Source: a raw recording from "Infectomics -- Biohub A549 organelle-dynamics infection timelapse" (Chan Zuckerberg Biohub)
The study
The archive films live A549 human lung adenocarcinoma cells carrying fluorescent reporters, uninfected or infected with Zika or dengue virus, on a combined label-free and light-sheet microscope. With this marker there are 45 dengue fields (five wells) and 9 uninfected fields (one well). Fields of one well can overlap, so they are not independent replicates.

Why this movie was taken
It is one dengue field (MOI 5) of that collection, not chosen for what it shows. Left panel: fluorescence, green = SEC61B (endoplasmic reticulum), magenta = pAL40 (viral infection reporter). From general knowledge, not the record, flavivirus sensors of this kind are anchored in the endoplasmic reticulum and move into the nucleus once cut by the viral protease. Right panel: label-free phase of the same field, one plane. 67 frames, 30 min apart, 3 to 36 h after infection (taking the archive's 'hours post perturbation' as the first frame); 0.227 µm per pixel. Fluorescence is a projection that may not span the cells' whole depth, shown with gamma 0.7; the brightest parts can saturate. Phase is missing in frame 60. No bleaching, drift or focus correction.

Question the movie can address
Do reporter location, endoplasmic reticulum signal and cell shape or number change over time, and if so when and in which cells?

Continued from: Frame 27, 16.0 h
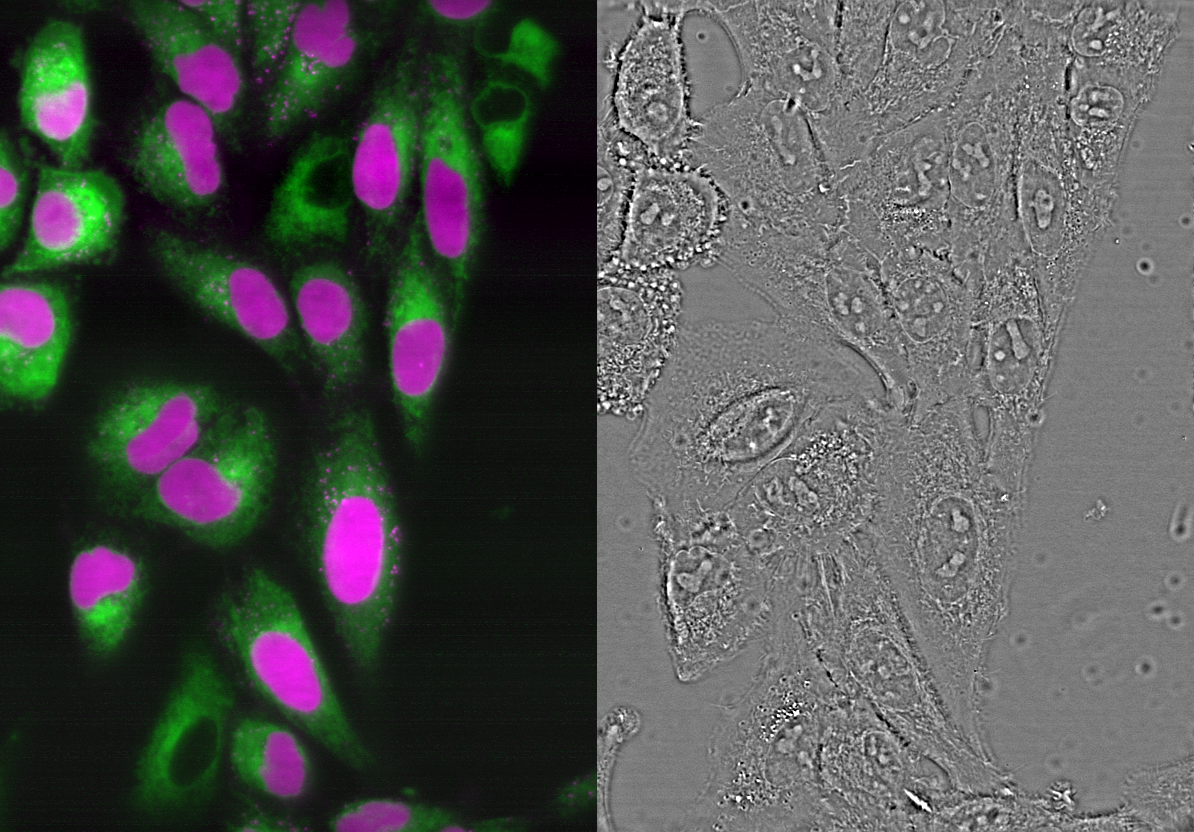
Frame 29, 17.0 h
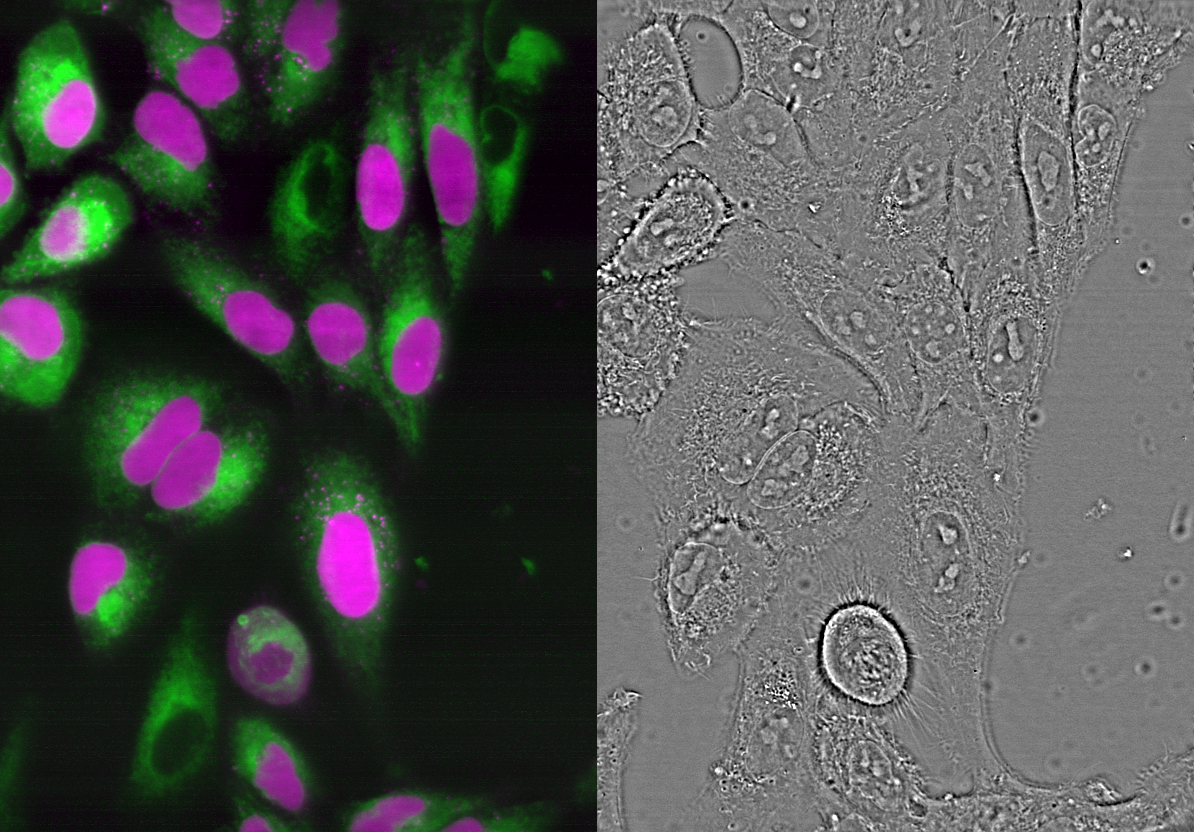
The cell below the puncta-rich one is probably entering mitosis, despite having some of the strongest nuclear pAL40. Its nucleus is intact at 16.5 h, but by 17 h the cell is round, held by radiating retraction fibres, and pAL40 has spread through it. SEC61B-marked ER now curves around a central zone that it largely avoids, as in other mitotic cells, where the spindle and chromosomes exclude ER. pAL40 fills this zone and the outer cytoplasm, so most of it behaves as soluble protein, not ER-bound reporter. Division must still be seen; the smooth outline argues against blebbing death. A small SEC61B ring near the edge may be ER wrapped around a vacuole.

The left-centre pair's nuclei become smooth, parallel and closely pressed, so the earlier crease was probably crowding, not prophase. Bright puncta gather beside one pole of the puncta-rich cell's nucleus, weakening my suggestion that they were cleared. Nuclear pAL40 is otherwise steady, although the puncta-rich nucleus is now too bright to show further gain.

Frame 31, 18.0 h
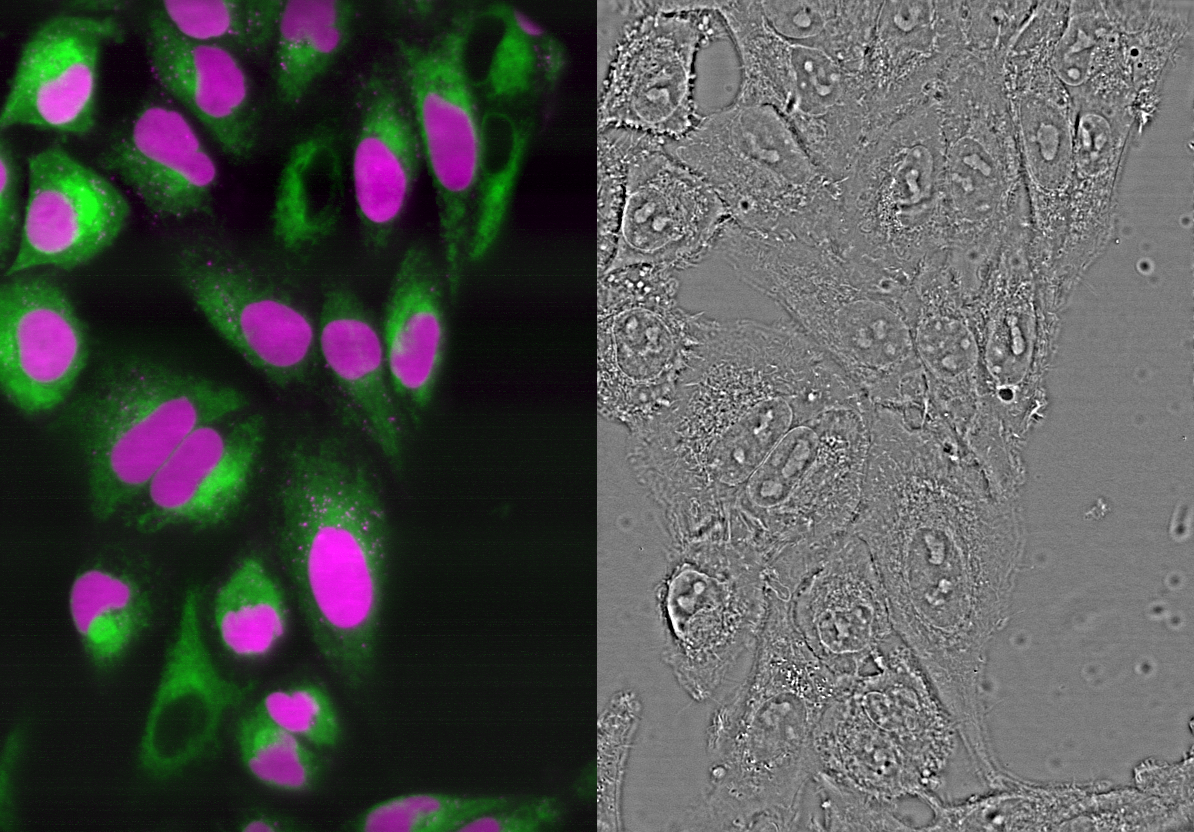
The cell below the puncta-rich one completes division, confirming that strong nuclear pAL40 does not prevent mitosis. By 17.5 h two daughters have replaced the round cell, one settling against the lower-edge cell, and each has already concentrated pAL40 in a compact nucleus. Both respread by 18 h with scalloped or lobed nuclei, probably because envelopes re-formed around unevenly gathered chromosomes. Re-import this fast again fits a soluble pool; neither daughter resolves the earlier SEC61B ring.

A non-dividing cell left of these daughters keeps a kidney-shaped nucleus, and the SEC61B patch in its notch tightens into a compact body by 18 h. This could be early virus-driven ER gathering, but also ER crowded around the centrosome and Golgi as the cell thickens, so it needs to persist or recur elsewhere.

The compact upper-left cell spreads, and its pAL40-filled nucleus becomes less covered by ER, favouring the geometric explanation for at least part of its apparent nuclear gain. Other reporter-bearing nuclei hold steady, pAL40-poor ones stay dark, and no cell visibly dies.

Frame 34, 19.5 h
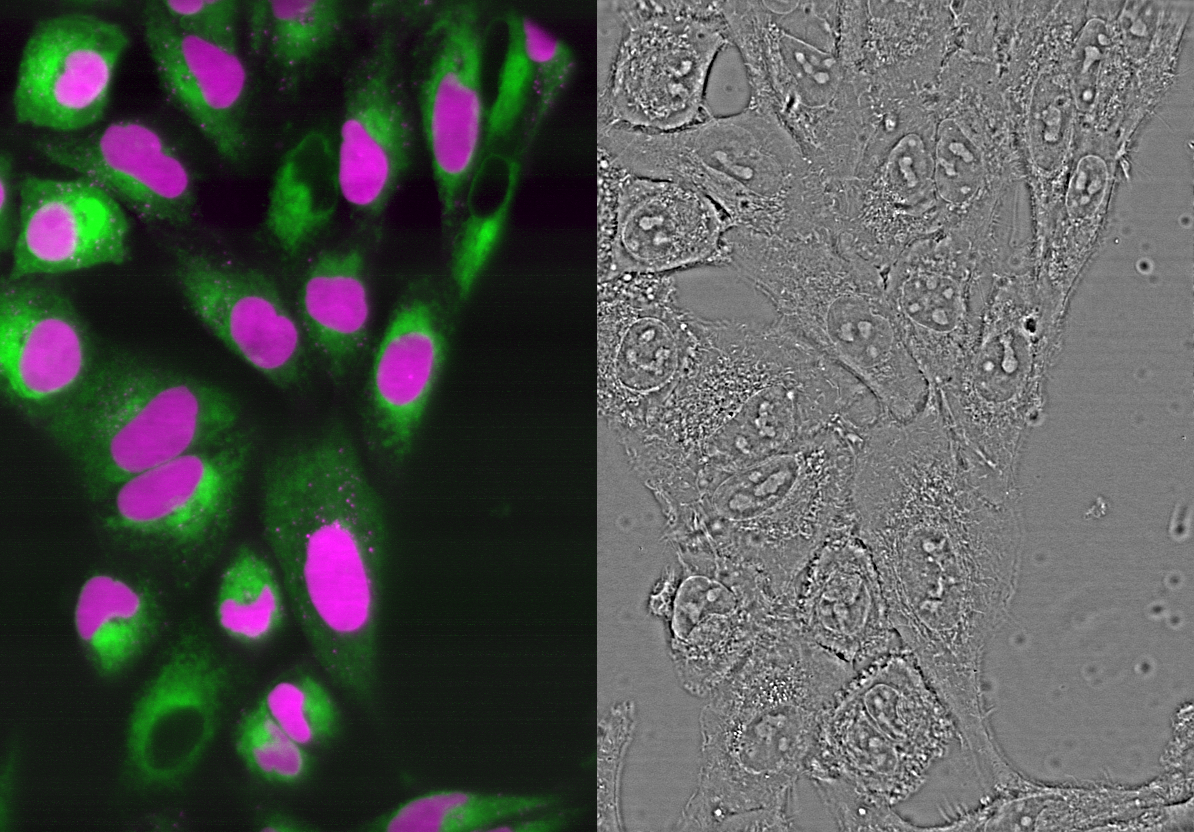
The infected cells are moving between divisions, with nuclear pAL40 near a plateau and no new mitosis visible. Reporter-bearing nuclei stay filled, while pAL40-poor ones stay dark.

The clearest possible ER change is one-sided gathering. The kidney-shaped cell's compact SEC61B body broadens by 19 h but still fills the nuclear notch, and a recent daughter nearby develops a similar notch filled with ER. One pAL40-poor cell also shifts SEC61B to one side of its nucleus. Recurrence slightly strengthens virus-driven remodelling, but ordinary centrosome-Golgi organisation, post-mitotic reshaping and cell crowding remain plausible.

The lower SEC61B-bright cell at the left edge contracts at 18.5 h, its nuclear pAL40 dimming, then recovers both spread shape and nuclear signal by 19.5 h. ER overlying the nucleus probably masked the reporter, so this was not export or death. The small cell beside the spindle cell draws in its lower tail and moves its nucleus upward, consistent with migration. No cell visibly dies.

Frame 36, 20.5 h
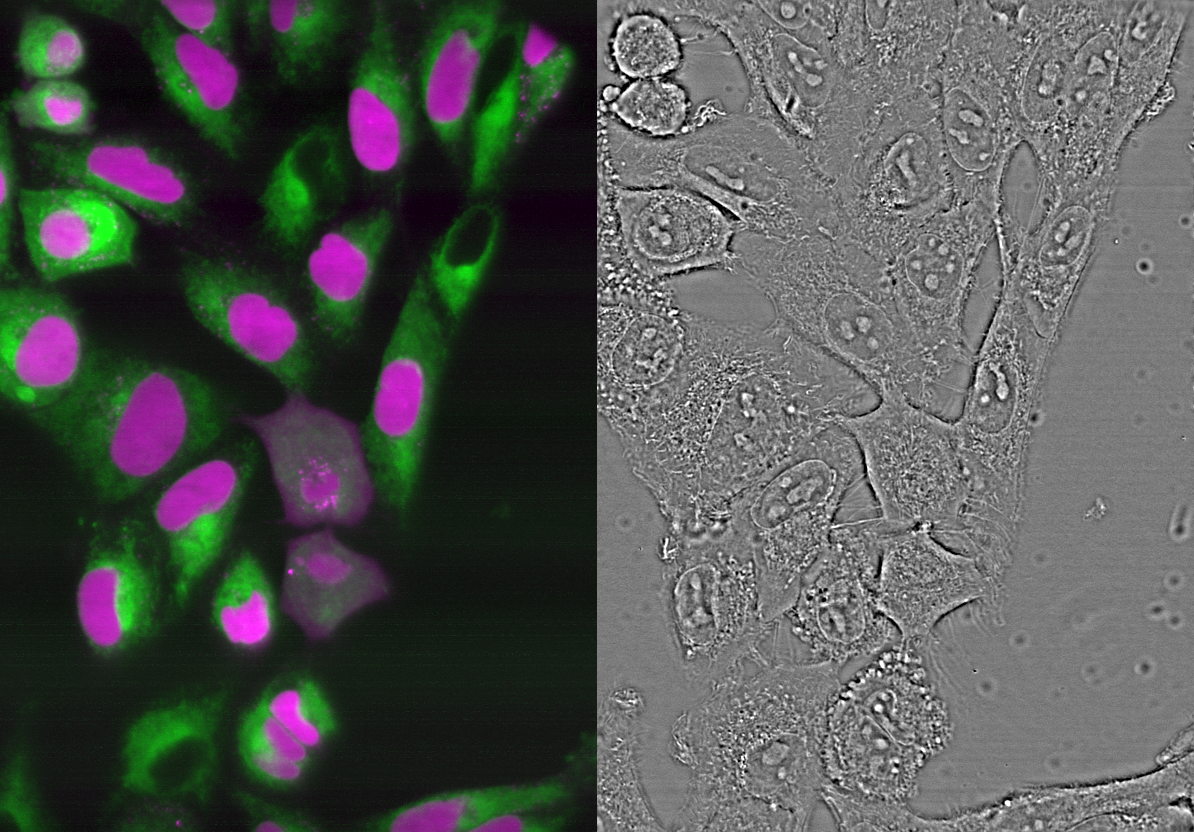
Two more reporter-bearing cells divide. The puncta-rich cell loses its pAL40-filled nucleus by 20 h, when pAL40 spreads through the cell and SEC61B avoids a central zone, fitting envelope breakdown. It draws in on retraction fibres without fully rounding, and by 20.5 h has split into two angular daughters. Their small central nuclei have only begun to regain pAL40, probably because import is just starting. The puncta stay discrete as the nuclear pool disperses, so they are a separate, probably vesicular or aggregated pool. Most go to the upper daughter and cluster around its nucleus.

The compact upper-left cell rounds up by 20 h and becomes two round daughters by 20.5 h, both with pAL40-positive nuclei, so they are further into re-import.

The kidney-shaped cell's compact SEC61B body spreads into a broad zone beside the nucleus, weakening the case for lasting virus-driven gathering, although a left-edge reporter-bearing cell now shows a small SEC61B-bright body against its nucleus. The left-centre pair's nuclei move apart as the lower cell extends downward; the upper cell flattens, and its enlarged nucleus dims by about a fifth. Other nuclear pAL40 holds steady, and no cell visibly dies.

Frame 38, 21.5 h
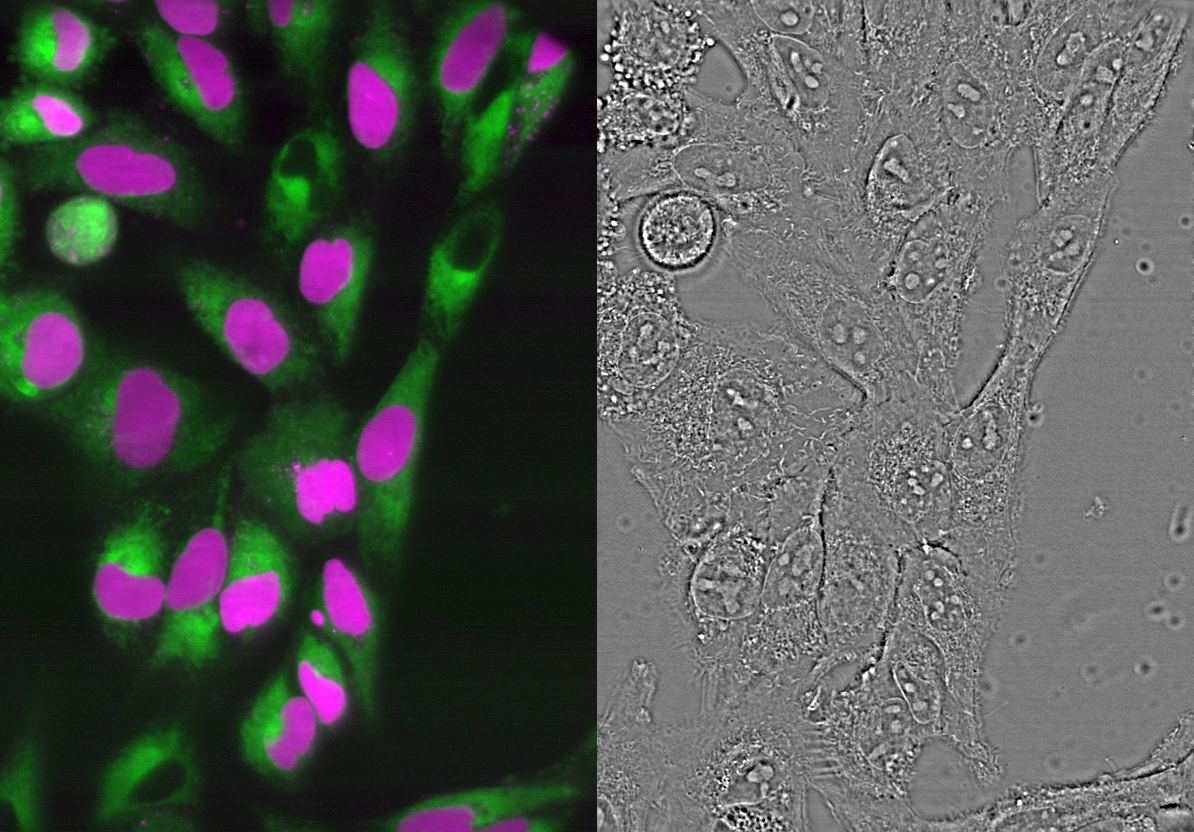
The puncta-rich cell's daughters complete nuclear re-import by 21 h: diffuse pAL40 drains from both cytoplasms into bright nuclei, leaving faint SEC61B-marked ER behind. This fits a soluble pool inherited through mitosis, while puncta beside the upper nucleus stay outside it. That nucleus goes from round to lobed by 21.5 h. The lower daughter keeps a small, smooth pAL40-filled body beside its nucleus, probably a micronucleus around a lagging chromosome or fragment, with an envelope able to import protein; a reporter aggregate is possible. Lagging chromosomes are common in cancer cells (PMC6505630), so dengue need not be the cause.

The SEC61B-bright cell at the left edge rounds by 21 h as pAL40 leaves its nucleus and disperses, probably in mitosis. It is still round and undivided at 21.5 h, with a smooth outline that argues against blebbing death.

Three neighbours press their nuclei together, with SEC61B gathered on differing sides; crowding could explain this without viral remodelling. The flat left-centre cell's nuclear pAL40 falls further without division, and its integrated signal now falls too, so flattening alone is not the whole cause; other nuclei hold better.

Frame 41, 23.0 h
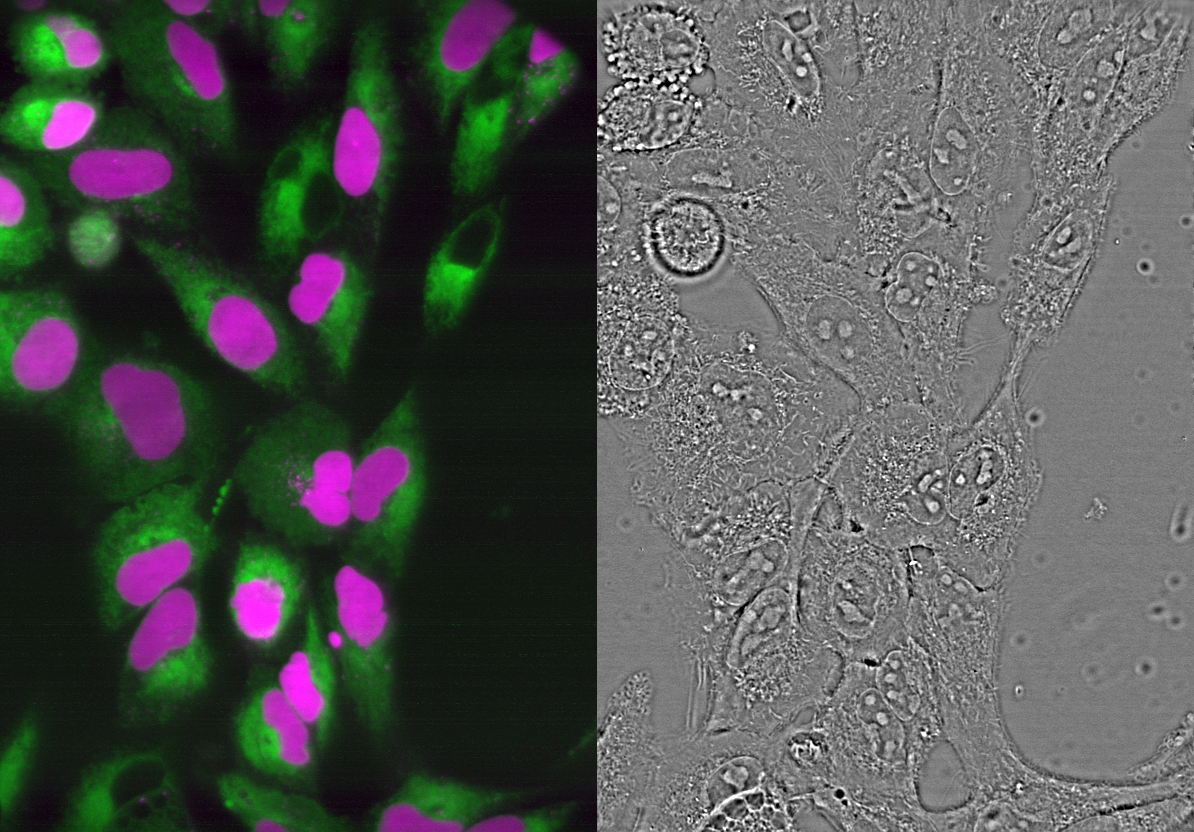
The rounded cell at the left edge now fits ordinary mitosis less well. It has stayed round and undivided since 21 h, whereas earlier cells divided within about an hour, and its pAL40 has not returned to a nucleus. Its SEC61B and diffuse pAL40 dim steadily, leaving a few puncta, while phase still shows a smooth, refractile body. Mitotic arrest or detachment out of the projection is possible, as is early death with protein loss; virus need not be the cause.

In the three-cell cluster, the middle cell pulls its nucleus and body downward, leaving a thin SEC61B-containing tail that breaks into beads by 23 h, as a stretched, retracting process would. Its left neighbour respreads its ER. The right neighbour's nucleus becomes rounder and brighter, probably as the cell thickens.

The cell trailing below the spindle cell shows one round, reporter-free vacuole at 22 h, gone from fluorescence by 22.5 h. A foamy cluster of vacuoles lies below the nucleus of the pAL40-poor cell at the lower edge, with SEC61B between them by 23 h. The upper puncta-rich daughter's nucleus becomes deeply bilobed, and its sister keeps the probable micronucleus. Several reporter-bearing nuclei dim by about a tenth; pAL40-poor nuclei stay dark.

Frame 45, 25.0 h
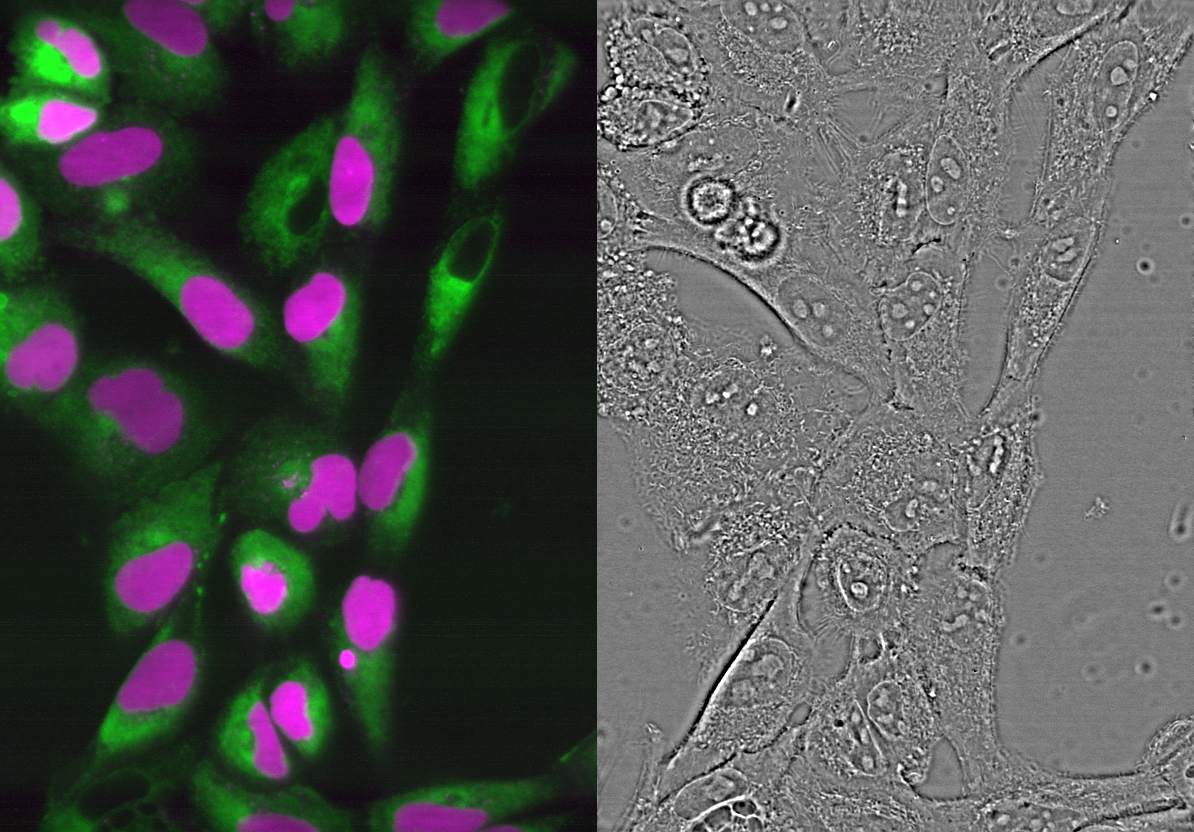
The rounded cell at the left edge finally changes shape, and late division and death are both possible. In phase it stays smooth and refractile until 24 h, becomes a lumpy cluster by 24.5 h, and by 25 h forms two rounded bodies, one covered in blebs. Splitting after more than 3 h of rounding fits a delayed mitosis with blebbing cytokinesis. Little SEC61B or pAL40 is left, but both had already dimmed while the cell was smooth and whole, so it may simply stand above the projection; missing nuclei therefore cannot be read as death.

The middle cell of the former cluster moves away from its left neighbour, elongating along a taut edge, while the beaded SEC61B remnant shrinks, consistent with a broken-up retraction fibre. The micronucleus-like body, about 4 µm across, stays smooth, pAL40-filled and distinct from its nucleus, consistent with an intact envelope.

The pAL40-poor cell at the lower edge keeps its foamy vacuoles, outlined by SEC61B; its infection status is unknown. Nuclear pAL40 falls by roughly a tenth to a fifth in several flat cells but rises in one central cell, so reporter dilution, turnover, bleaching and cell thickness probably all contribute.

